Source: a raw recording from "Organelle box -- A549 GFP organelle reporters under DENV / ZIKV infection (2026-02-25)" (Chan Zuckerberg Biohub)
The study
Live A549 human lung adenocarcinoma cells, each well carrying one GFP-tagged organelle marker, were imaged in 3D every 6 h on a spinning-disk confocal in four conditions: two uninfected replicate wells, a Dengue-virus-infected well and a Zika-virus-infected well. The collection allows organelle markers and cell appearance to be compared across conditions over time.

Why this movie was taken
It is one of 8 fields from the Zika well (D3) with this marker; the same marker was filmed in Dengue (C3) and uninfected (A3, B3) wells. Left panel: GFP-tagged NCLN, a marker for endoplasmic reticulum, as a maximum projection that may not span the full cell depth (gamma 0.7; brightest parts can saturate). Right panel: the same field in label-free phase, one plane, reconstructed from brightfield. Scale 0.352 µm per pixel. Only 4 frames, at 0, 6, 12 and 18 h after the first; filming began a few hours after virus was added, dose not given. No channel shows which cells are infected. Cells can move, divide or detach unseen between frames. No correction for bleaching, drift or focus. The field was not chosen for its content and may be uneventful.

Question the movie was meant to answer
In a Zika-infected well, do the distribution and brightness of the ER marker, and the shape, number and attachment of the cells, change over 18 h or stay the same?

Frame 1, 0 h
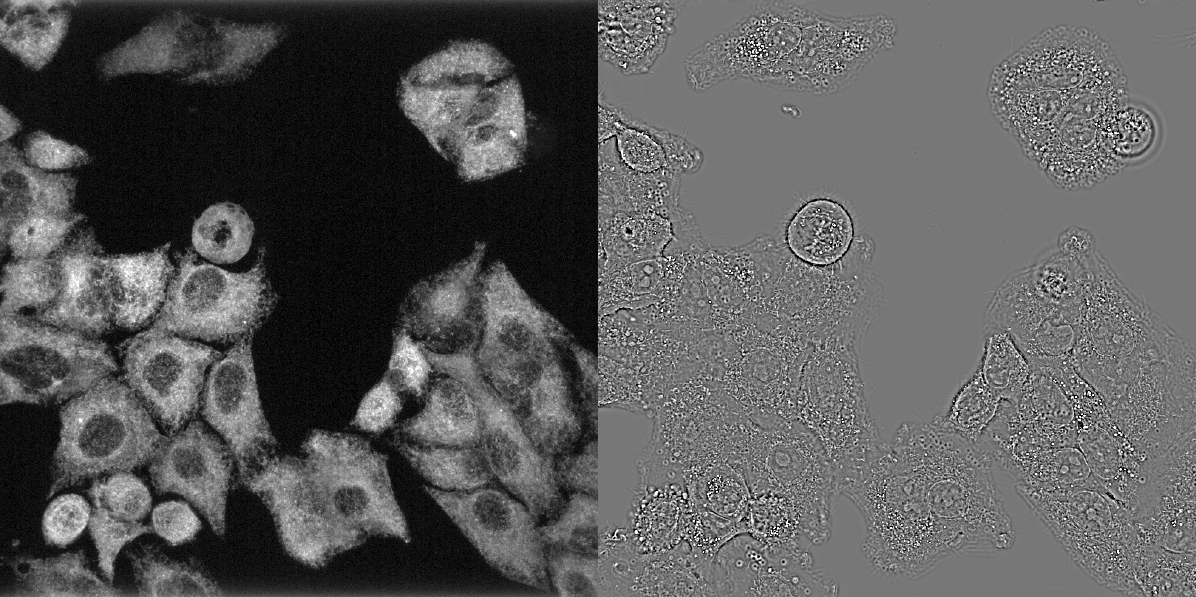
These A549 lung epithelial cells carry GFP on NCLN (nicalin), an ER membrane protein that in other work belongs to the machinery helping multi-spanning proteins insert into the ER membrane. The ER is one continuous network, running from the nuclear envelope through dense perinuclear sheets to thin peripheral tubules. Zika depends on it: in other studies the virus makes its polyprotein there and folds the membrane into replication compartments, often gathered beside the nucleus. The experiment asks whether that takeover, or later cell death, shows up as altered NCLN distribution or cell loss.

A few hours after virus was added, most cells look well attached and organised. They lie flat in islands with open space between them, and NCLN fills the cytoplasm, is denser around many nuclei, and thins to a lacy mesh at the margins. Nuclei exclude most of it. NCLN level varies between neighbours, probably reflecting both expression and cell thickness, so brightness alone cannot mark infection.

One round cell beside the left island keeps its ER around an irregular cleared centre, which suggests mitosis, though rounding under stress is possible. Several smaller, compact, bright cells near the island's lower edge could be recent daughters or poorly spread cells. No ER change can yet be attributed to Zika.

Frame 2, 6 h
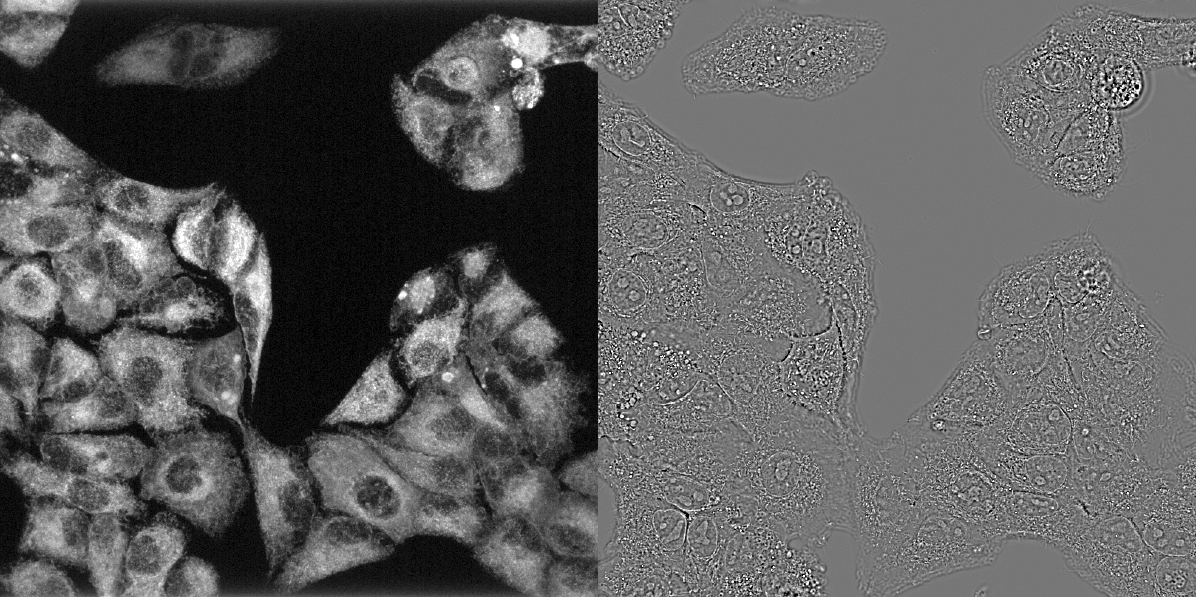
The population is still growing and spreading, about as fast as in uninfected wells, while a few cells in each colony begin to reorganise their ER. Cells cover about 59% of the field against 51% at 0 h, a relative gain of about 17%; three uninfected fields gained 12 to 24% over the same interval. The left island is more crowded and has closed up with its right-hand neighbour along the lower side. The rounded cell is gone from its edge, where two bright cells now lie side by side with facing nuclei. They could be its daughters, which would favour mitosis, but 6 h gaps prevent tracing. The compact bright cells near the lower edge are no longer evident, so they probably spread rather than died.

New here, one cell in the left island gathers NCLN into a dense central mass beside rounded, dim lobes, and a cell close by carries several bright globules in otherwise diffuse ER. At the right island's apex two cells also hold compact masses, one with bright globules. A cell reaching the upper right colony from outside carries an intensely bright mass and globules. Zika-induced membrane remodelling is a plausible cause, but stress or clumped tagged protein could look similar. Most cells keep ordinary perinuclear ER. On that colony, a round, granular cell with bright NCLN clumps is probably dying; a rounded body already sat there at 0 h, so infection need not be the cause.

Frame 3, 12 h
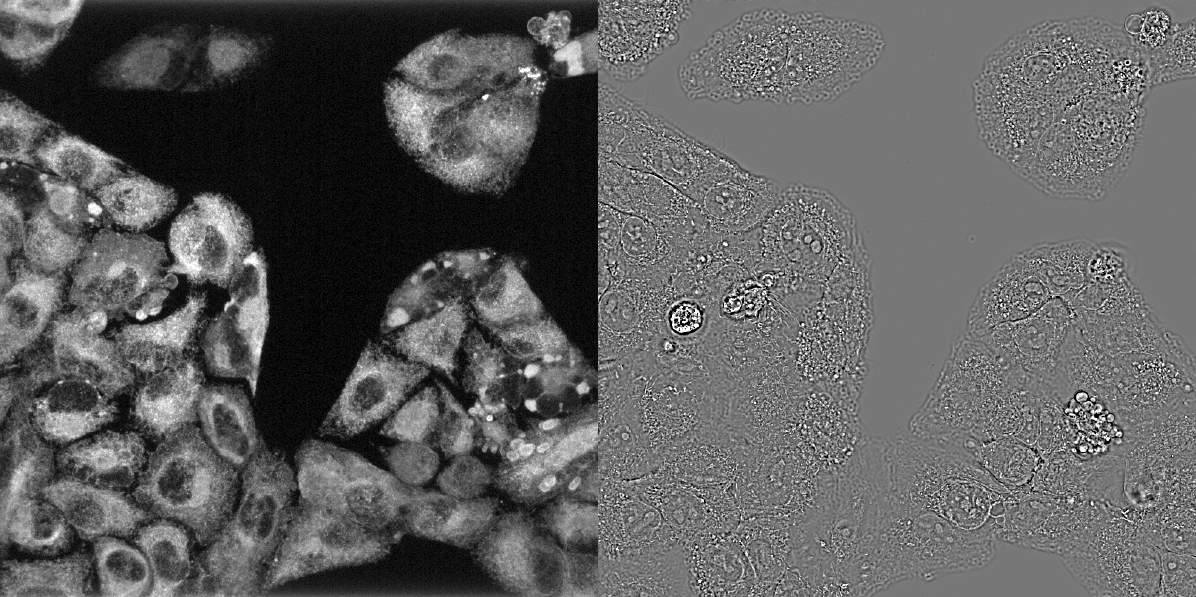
The cells are now diverging: more of them pack their ER beside the nucleus and several are dying, while most stay attached. Growth has slowed, with covered area up only about 5% since 6 h against 8 to 24% in three uninfected fields. In the left island, some cells gather NCLN into a dense mass against an indented nucleus, one with a sharp boundary and a thinned remaining cytoplasm. The isolated pair above is easiest to follow. Two nuclei lay back to back at 6 h, each cell's ER spread on its outer side; now each cell has drawn that ER into a compact mass. In HeLa cells, Zika concentrates ER beside the nucleus and thins the rest, from about 16 h after infection (PMC10754076). Infection is therefore more plausible than at 6 h, though unproven: uninfected cells also hold ER on one side of an indented nucleus, usually with a softer boundary.

In the right island, one cell has broken into a cluster of blebs, suggesting apoptosis. Cells near it and at the apex hold bright globules among dim spaces. Phase shows no matching vacuoles, and the apex cells remain spread with visible nuclei, so ER disorder there precedes any loss of attachment. Rounded bodies and fragments also appear in the left island, one close to where a cell with a dense mass lay at 6 h, although its identity cannot be traced. On the upper right colony the granular cell now shows as bright specks, and a second, blebbed body lies nearby, which supports the earlier reading of death. Neighbours remain spread, so loss is patchy.

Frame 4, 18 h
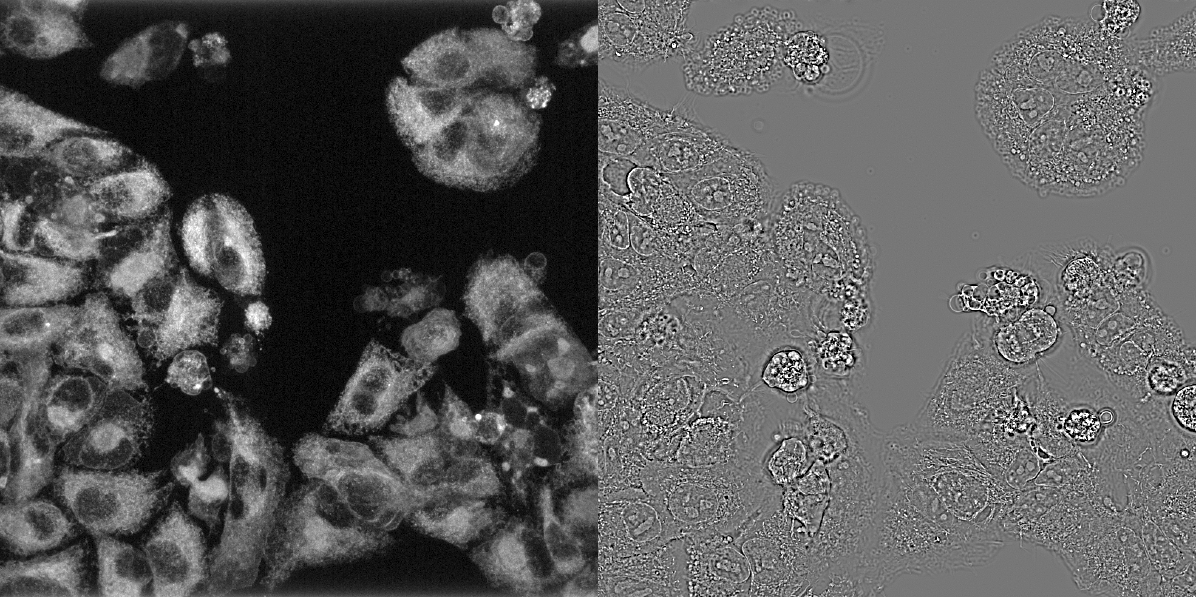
Cell loss now outpaces replacement, while many surviving cells keep ER packed beside the nucleus. Covered area falls from about 62% to 57% of the field, whereas three uninfected fields kept gaining. The thin, bright cell and its neighbour at the left island's edge are no longer spread there; rounded, blebbed bodies sit along that edge. NCLN is nearly absent from a clearing below them, but phase still shows faint cell material across it and the two islands still meet along their lower side, so the sheet has thinned there rather than parted. The right island's apex, where cells held globules at 12 h, has broken up into blebbing remnants, and rounded bodies also lie within that island. Shrinkage with blebbing suggests apoptosis, possibly with secondary lysis. One smooth, two-lobed rounded cell without such fragmentation could instead be dividing.

In the left island, two adjacent cells each hold a dense NCLN mass against a crescent-shaped nucleus, leaving a sparse outer mesh. A shrunken cell or pair bordering the clearing contains two compact masses, although collapse alone could condense ER. The isolated pair gives the clearest link: one member survives with its mass still packed beside its nucleus, while a blebbed body lies where its partner, also packed at 12 h, had been. Packing can therefore precede collapse, but it does not fix when a cell dies. Zika-driven remodelling and killing fits, and in other A549 cultures Zika causes rounding from about 24 h after infection (PMC9431523). The uninfected fields lack comparable death, which weakens crowding or imaging stress as the sole cause.

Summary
A549 cells maintain one continuous ER, and NCLN (nicalin) marks its membrane, where in other work it helps multi-spanning proteins insert (PMC7505659). Zika uses the same membrane to make its polyprotein and build replication compartments. At 0 h most cells were spread, with ER densest around the nucleus and lacy at the margins. By 6 h the islands were more crowded and joined below, so growth continued, although a few cells in each colony already held dense NCLN masses or bright globules and one granular cell was probably dying. By 12 h more cells packed ER against indented nuclei, growth slowed, and blebbing bodies appeared inside both islands. By 18 h rounded, blebbed bodies lay along the left island's edge, at the right apex and inside the right island, and a clearing with little NCLN had formed, while the islands still touched below and many cells stayed spread. Virus-driven ER remodelling followed by apoptosis fits this order, but infection was never seen directly.

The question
The movie answers it partly. NCLN distribution changed in a subset of cells, from even perinuclear ER (0 h) to juxtanuclear masses and globules (6 to 18 h). Small bright NCLN spots, dying fragments included, covered about 0.3, 1.0, 1.7 and 0.9% of cell area at 0, 6, 12 and 18 h; in three uninfected fields they fell to below 0.2% by 18 h. Typical brightness stayed level to 12 h and dipped about 10% at 18 h, no more than in two of the three uninfected fields, so it does not mark infection. Cells covered 51, 59, 62 and 57% of the field: spreading, then net loss. Uninfected fields gained area throughout and had few dying bodies at 18 h, so crowding, imaging or the tag alone is a weaker explanation. A second Zika field also gained globules and lost area, but both Zika fields come from one well. One-sided perinuclear ER also occurs in uninfected cells, so only sharply bounded masses with thinned cytoplasm, globules and death set this field apart. Attributing these to Zika in a given cell still needs an infection marker.

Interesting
1. Some cells hold bright NCLN globules among dim, rounded spaces (6 and 12 h). At the right apex they appeared in spread cells before that apex broke up by 18 h. Globules were also prominent in the second Zika field and rare in the uninfected ones. In other work Zika causes ER-derived vacuolation and paraptosis-like death (PMC6971992), so these may be collapsed ER beside vacuoles. Confidence in that structure is low, because phase shows no matching vacuoles; clumped tagged protein would look similar. Staining for viral envelope and NS3, a luminal ER marker and electron microscopy would test it.

2. In the isolated pair both cells packed their ER by 12 h, but by 18 h one was apparently a blebbed body while the other remained attached with its mass still packed. Packing may be a stage before death whose length varies from cell to cell. Confidence is low, given one pair and 6 h gaps. Imaging every 10 minutes with caspase and infection reporters would test it.

3. The upper right colony stayed spread beside dying bodies through 18 h. Its cells may be uninfected, infected later or protected by interferon; in other work RIG-I signalling protects A549 cells from Zika-induced apoptosis (PMC7349056). The persistence is clear; the cause is a guess. Viral RNA and interferon-response staining, with and without JAK inhibition, would separate these.

